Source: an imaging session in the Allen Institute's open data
# Inhibitory neurons in visual cortex pulse with a novice mouse's licks and keep signalling a motionless picture

For 37 minutes, a mouse early in its training licked a spout about every three seconds, mostly for nothing. Averaged over these attempts, nine in ten of the inhibitory neurons recorded in its primary visual cortex became more active, although the screen had not changed. The surge was as large as the one evoked by a new picture. Then the mouse gave up, and the pictures kept coming for another 23 minutes.

This behaviour made a useful experiment. Because early licks postponed the next picture, single motionless gratings stayed up for as long as two minutes. Because the mouse quit, the same cells met the same gratings with and without a response. The inhibitory population carried three signals at once: a brief report that the picture has changed, a wave that accompanies movement, and a lasting pattern that identifies which stripes are on the screen.

## The cells and the task

Inhibitory neurons are a minority of cortical cells, but they control when and how strongly the excitatory majority fires. From other work, parvalbumin (PV) cells inhibit cell bodies and track local excitation. Somatostatin (SST) cells inhibit dendrites and favour large, high-contrast patterns. VIP cells mainly inhibit SST cells, and layer 1 contains further types that receive long-range input. Their sensitivity to the animal's state varies systematically with molecular type (Bugeon et al., 2022).

In this Allen Institute session, a male mouse nearly five months old expressed the calcium indicator jGCaMP8s in inhibitory neurons of all classes. Eight planes, 42 to 312 µm deep, were imaged about 11 times a second in a column 400 µm wide. They span layer 1 and layer 2/3 and perhaps reach layer 4. The account rests on 424 cell bodies of unknown molecular type. Activity is given as ΔF/F, fluorescence relative to a cell's baseline, and rises are in percentage points.

The head-fixed mouse stood on a wheel facing a static grating, which turned abruptly by a quarter turn 231 times. A lick 0.15 to 1 s after the turn earned water, and a premature lick restarted the wait. There were four gratings, at 0°, 90°, 180° and 270°. Gratings half a turn apart share an orientation and presumably differ in where their light and dark bars fall.

While it worked, the mouse made short bouts, typically of two licks, a median of 2.8 s apart. They aborted 629 of 726 trials. It caught 73 of 83 changes (88%), but its licking rhythm alone would have caught about 54%. The margin over luck was small in the first 20 minutes (97% against about 82%) and large in the last seven minutes of work, when licking slowed (81% against 26%). So the mouse could use the change but was poor at waiting for it. After minute 37 it caught one change in 131, and licked none of 12 free drops within three seconds. Perhaps it was sated. It now spent half its time in motionless spells longer than ten seconds, yet also ran more (17% of the time against 4%).

## 1. Licks come with a wave through nearly the whole population

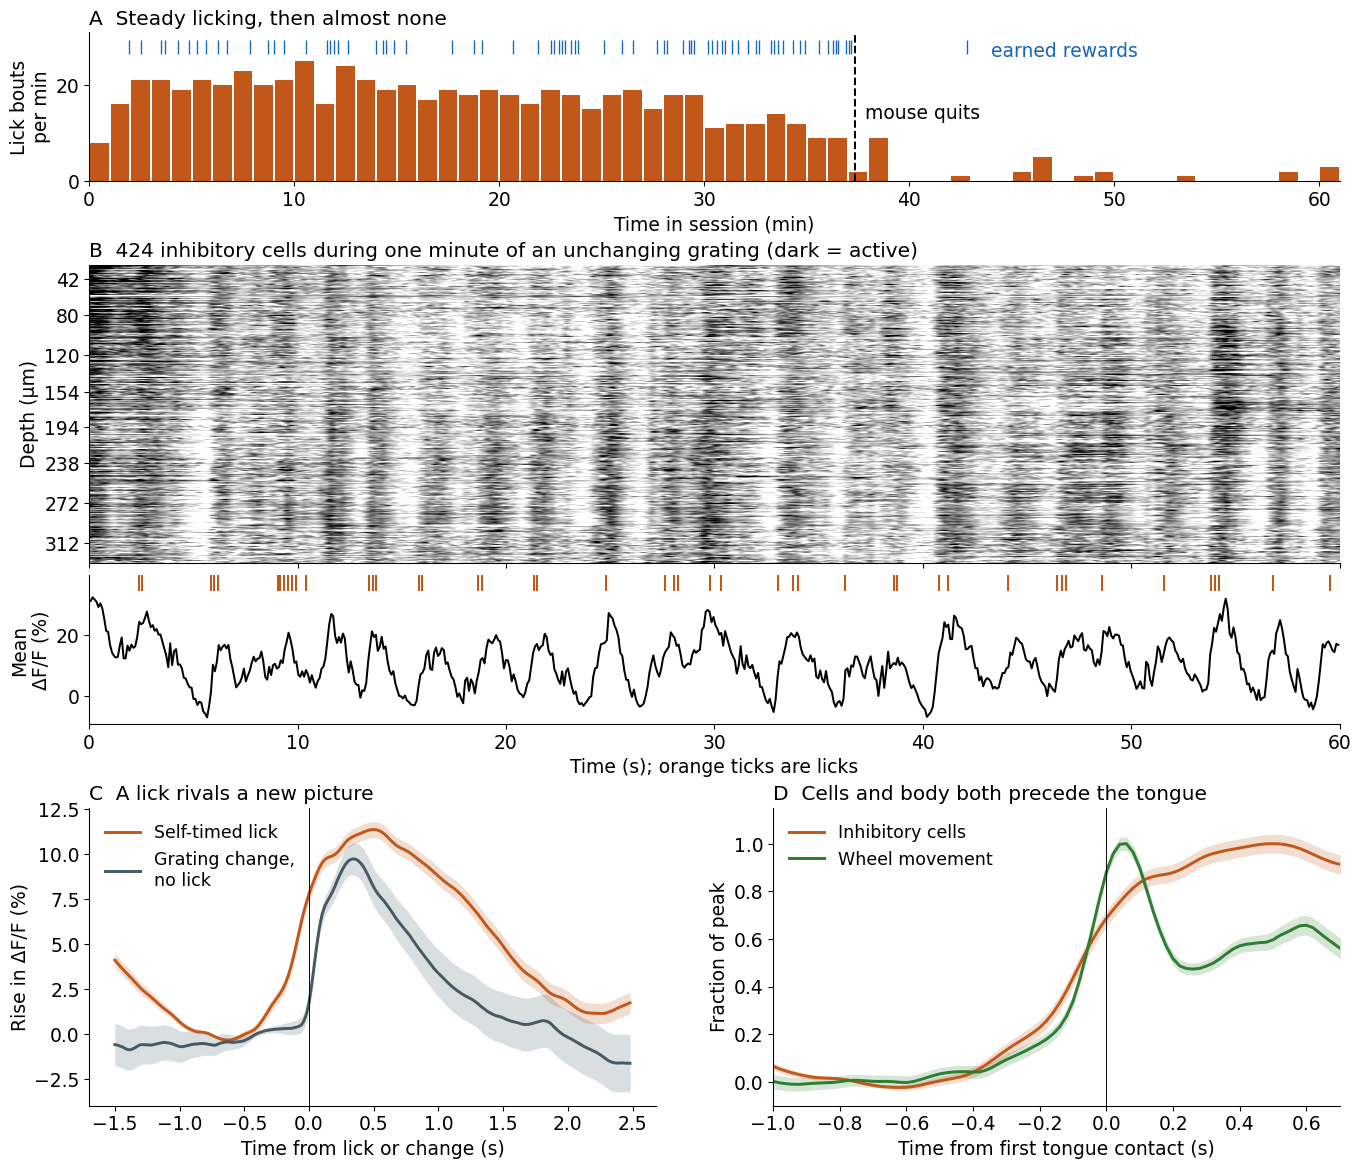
*Licking over the session (A), one example minute (B), and averages around licks and changes (C, D). Shading in all line plots is the standard error across events.*

Around 417 self-timed lick bouts, made with no change of picture and no water, 380 cells (90%) increased their activity and 12 decreased it. The average cell rose by 10 points. The wave peaked half a second after tongue contact and had fallen halfway by 1.4 s. It appeared on 88% of bouts and recruited at least 81% of the cells at every depth.

For comparison, 124 changes that the mouse ignored excited 309 cells (73%), suppressed nine, and raised the average cell by 8 points. The comparison somewhat flatters the lick, which starts from the trough after the previous wave. Still, licks came many times more often than changes, so most surges in the working mouse were tied to its own actions.

The wave is not specific to licking. Thirty-four twitches of the wheel without a lick, mostly after the mouse had quit, produced a wave twice as large in much the same cells (correlation across cells, 0.71). Running raised activity in 350 cells and lowered it in eight, in line with reports that it activates PV, SST and VIP cells alike during visual stimulation (Pakan et al., 2016).

Shaking of the brain is an unlikely source. The wave had the same sign in nearly all cells, and it was no larger for the quarter of licks that moved the wheel most than for the quarter that moved it least (9.7 against 10.0 points). It stayed positive in 83% of cells even when the entire glow of the surrounding tissue was subtracted.

The likely cause is a signal of movement or arousal, delivered through the thalamus, cortical feedback or neuromodulators. A serious rival is that the eyes move with each lick and sweep the stripes across the retina. In monkeys, such retinal effects explain most apparent movement signals in visual cortex (Talluri et al., 2023). Here orientation preferences during licks only weakly matched those during changes (rank correlation 0.17). Yet the picture did shape the wave. Its size depended on the grating in about a quarter of the cells, and a single wave identified the grating 67% of the time, where chance is 25%. Either eye movements or an internal signal that amplifies visual drive could do this.

## 2. The wave starts before the tongue arrives, along with the body

About 0.2 s before contact, just over half of the cells were already rising. By contact, the population had completed about two thirds of its climb. This could pass for a signal of intention, but the wheel also began to move early. The cells reached a fifth of their peak 0.22 s before contact and the wheel about 0.14 s before. At half of peak, the gap was 0.03 s or less. A lead shorter than one imaging frame is no evidence that visual cortex initiates the act. More probably, cells and muscles receive the same command.

The cells did reveal whether the picture had just changed. Between 0.2 and 0.1 s before contact, their pattern separated 56 licks that followed a change from the self-timed ones almost perfectly. On held-out licks the score was 0.99, where 0.5 is chance, against 0.77 for mean activity alone. This is most simply the visual response riding on the movement wave. The two recruit overlapping cells in different proportions (correlation 0.49). Thus an impulsive lick was not preceded by a copy of the response to a real change. Nor did activity just before a change predict reaction time (correlation 0.12 across 61 changes, not significant).

## 3. A motionless grating sets a lasting pattern of activity

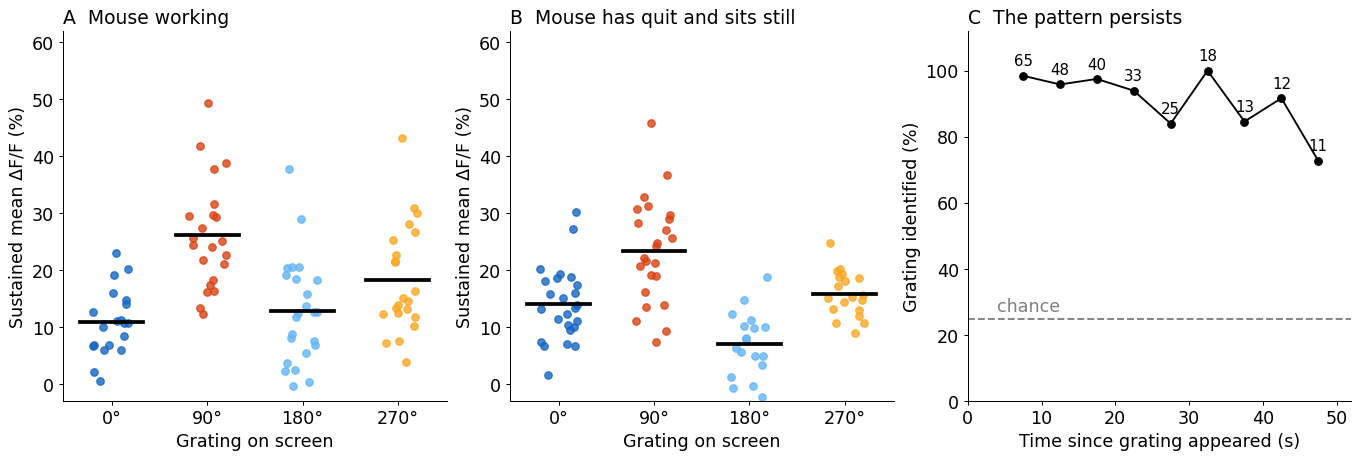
*A, B: each dot is the population's mean activity under one grating, from four seconds after it appeared until the next change. C: how often the cells identified the grating, with the number of presentations above each point.*

The burst evoked by an ignored change peaked at 0.35 s and had halved by 0.85 s. The cells did not then return to a common resting level. From four seconds onward, 397 of them (94%) held a level that depended on the grating, after allowing for movement and time in the session.

One grating dominated. In the working mouse, mean activity was 26% under the 90° grating, 18% under 270°, 13% under 180° and 11% under 0°. After the mouse had quit and was sitting still, the values were 23%, 16%, 7% and 14%. The lead of 90° therefore held across states, although the two weakest gratings swapped places. Of the 397 selective cells, 269 were most active under 90°. The grating could thus shift the standing level by about 15 points, more than a lick did.

Orientation cannot be the whole explanation, because 327 cells (77%) distinguished gratings half a turn apart. A readout trained only on the period after quitting identified which of the four gratings was showing on 86 of 88 presentations from the working period. The reverse test gave 130 of 142. The readout was still right on 31 of 33 presentations 20 to 25 s after the grating appeared, and on 8 of 11 after 45 to 50 s. Wheel movement alone performed at chance, and fully subtracting the surrounding glow barely mattered (85 of 88). Lick rate did not differ detectably between gratings.

One possible reason is that a column this narrow views a small part of the screen. If the bars are broad, most of its cells face the same bar or edge, and a half turn can replace light with dark for all of them. Inhibitory cells pool many neighbouring inputs, so they would inherit that shared bias. On this reading, 90° is special only for this patch of cortex. Receptive fields were not mapped, so this is a guess. Small eye movements may keep refreshing the signal, and differences in pupil size may contribute.

## 4. Slow cells favour a blank screen, and fast cells favour the grating

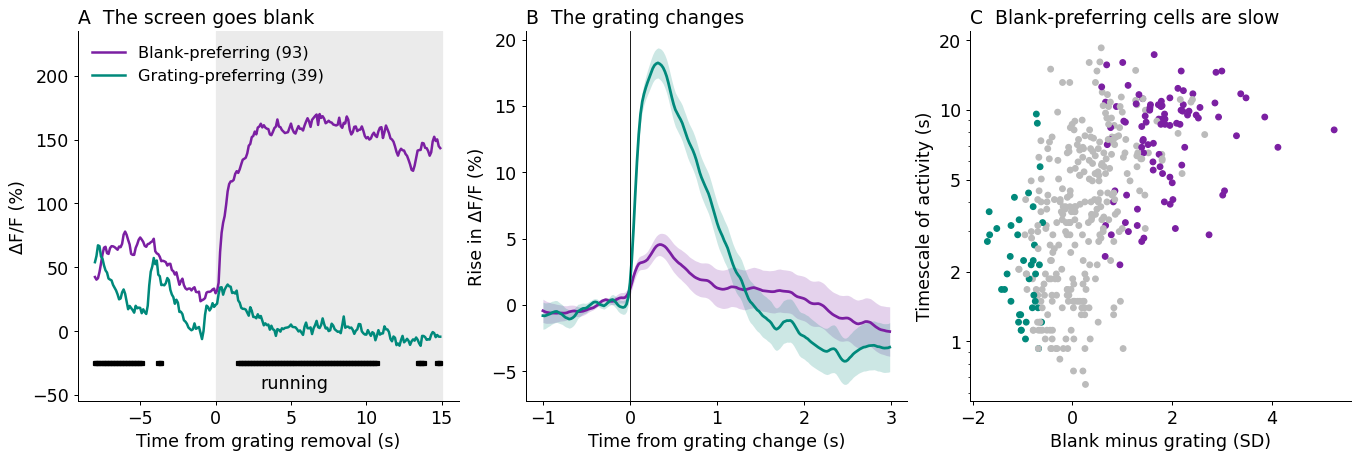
*The two ends of the population when the grating was removed (A, a single event that helped define the groups) and when it changed (B). In C each dot is a cell, and its preference for the blank is in standard deviations of its own activity.*

For about 20 s before and after the task, the screen was presumably blank. Cells that were active during the first blank tended to be active during the second, an hour later (correlation 0.55). Ninety-three cells (22%) preferred the blank both times, by at least half a standard deviation, and 39 (9%) preferred gratings. The rest lay on a continuum between them.

When the last grating vanished, the blank-preferring cells leapt from 29% to 117% within one second, before the mouse began to run. They averaged 146% during the blank, against 61% when the mouse ran at the same mean speed in front of a grating. The grating-preferring cells sank to baseline, from 40% under those matched conditions. The leap may reflect arousal as well as release from suppression. Blank-preferring cells occasionally surged above 120% under a grating, and took several seconds to subside when the first one appeared.

The two blanks predicted how the cells behaved for the whole hour. Blank-preferring cells fluctuated slowly, with a median timescale of 8.8 s, meaning the delay over which a trace loses most of its resemblance to itself. Grating-preferring cells had a timescale of 2.1 s. The relation held across all cells (rank correlation 0.62). Much of the slowness probably follows the animal's state, since in long still spells the timescales shrank to 2.6 and 1.1 s. Slow cells responded little to a change (3 points against 15) or a lick (5 against 16), but strongly to running (48 against 22). They made up 32% of cells in the upper 120 µm and 6% at 238 to 272 µm, although their share rose again to 25% in the deepest plane.

Other work shows that high-contrast gratings suppress many VIP cells and drive SST cells (Millman et al., 2020). A reasonable guess is that the slow group is rich in VIP and layer 1 cells, and the fast group in SST and perhaps PV cells. The two groups did not behave as a simple seesaw, however. While the mouse worked, their slow fluctuations were unrelated (correlation 0.07) and their fast ones moved together (0.48). If they inhibit each other, shared input hides it.

## 5. Quitting leaves the first visual response nearly intact

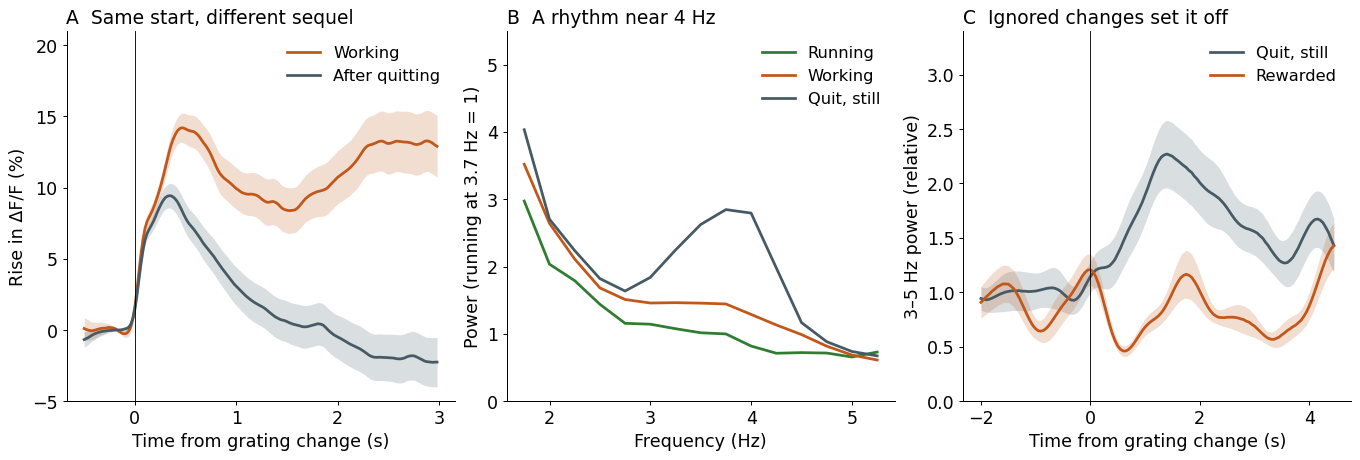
*A: responses to a change before and after the mouse quit. B: power of population fluctuations in three states. C: power near 4 Hz around a change, relative to that before changes in the still mouse.*

About 0.1 s after a change, the population had risen by 6.7 points in the working mouse and 5.9 after it had quit, a difference close to the noise. This comparison uses changes with no immediate lick. The same cells carried both responses (correlation 0.90), and only one of the 424 differed significantly.

The responses then parted. At 0.3 to 0.7 s they measured 13 and 8 points. At 1.5 to 3 s the working circuit was still 12 points up, while the disengaged circuit was back at baseline, and 257 cells differed. That later period contains licking, drinking and body movement, so it cannot be credited to attention or reward as such.

The early response is probably driven from the thalamus with little regard to motivation. The response to ignored changes was largest in the two planes nearest the main thalamic input layer: 13 points, against 5 at 120 to 194 µm and 8 in the top two planes. The lick wave was also largest at those depths, however, so depth does not identify the source. News of the change still reached these cells when the mouse stopped answering. The failure to act probably arose further along the pathway.

## 6. In the idle mouse, an ignored change strengthens a 4 Hz rhythm

Once the mouse had quit and was still, the population developed an oscillation peaking near 3.7 Hz, in step across all eight depths. Power in that band was 2.5 times its level during running and 1.7 times its level during work. Changes of grating amplified it. Between 1 and 2.5 s after 85 changes seen by the still mouse, power was 2.1 times its earlier level, and it rose on 63 of them. There was no significant rise after rewarded changes (1.0 times), or after ignored changes when the mouse was moving (1.1 times). The rhythm was stronger in the surrounding glow than in the cell bodies, whose rise fell to about 1.5 times with that glow fully subtracted.

The rhythm depended on the picture. It grew most after the 180° grating (3.2 times), which left the still mouse's inhibitory cells least active, and least after the 90° grating (1.4 times), which left them most active. This dependence makes breathing an unlikely source, though breathing was not measured. The timing across planes also argues against a faster heartbeat sampled too slowly.

Visually evoked oscillations of 3 to 5 Hz are known from electrical recordings in mouse visual cortex. They reduce the responsiveness of its neurons (Einstein et al., 2017) and have been tied to the loop between thalamus and cortex (Nestvogel and McCormick, 2022). The rhythm here is probably the same one. One guess is that weak sustained drive lets thalamic cells slip into bursting, which would explain why the least effective grating was the best trigger.

## 7. Activity is dense, and almost no cell is indifferent

These neurons did not fire in rare, isolated episodes. The median cell spent 32% of the session clearly above its own floor. It produced about three large calcium events a minute, each about 70 points high and 2 s wide at half height. Such events probably reflect trains of spikes, and smaller ones are lost in the noise. The most responsive tenth of the cells supplied only 35% of the response to a change and 25% of the lick wave. Of all cell pairs, 92% were positively correlated, with a median of 0.31, or 0.20 after fully subtracting the surrounding glow. Broad pooling of shared excitation is the likely cause.

Judged by ignored changes alone, 106 cells would have been called unresponsive. Yet 101 of them held different levels under different gratings. Only five cells showed neither kind of visual signal, and all five followed licking or running. Cells that never lit up may have escaped detection, so this describes the visible population.

## What this session can and cannot say

This is one column in one mouse on one day. Work always preceded idleness, so motivation is entangled with elapsed time. Eye position and pupil size were unavailable, and no excitatory cells were recorded, so any effect on them is inferred. Cells at the image border were left out, because many apparently drifted out of view.

What remains is a population whose baseline is itself a signal. The picture sets most cells' standing level for tens of seconds, and the animal's movements lift nearly all the cells together. The response to a change, which is what the mouse is being taught to use, arrives on top of both, and begins in much the same way whether or not the mouse acts on it.

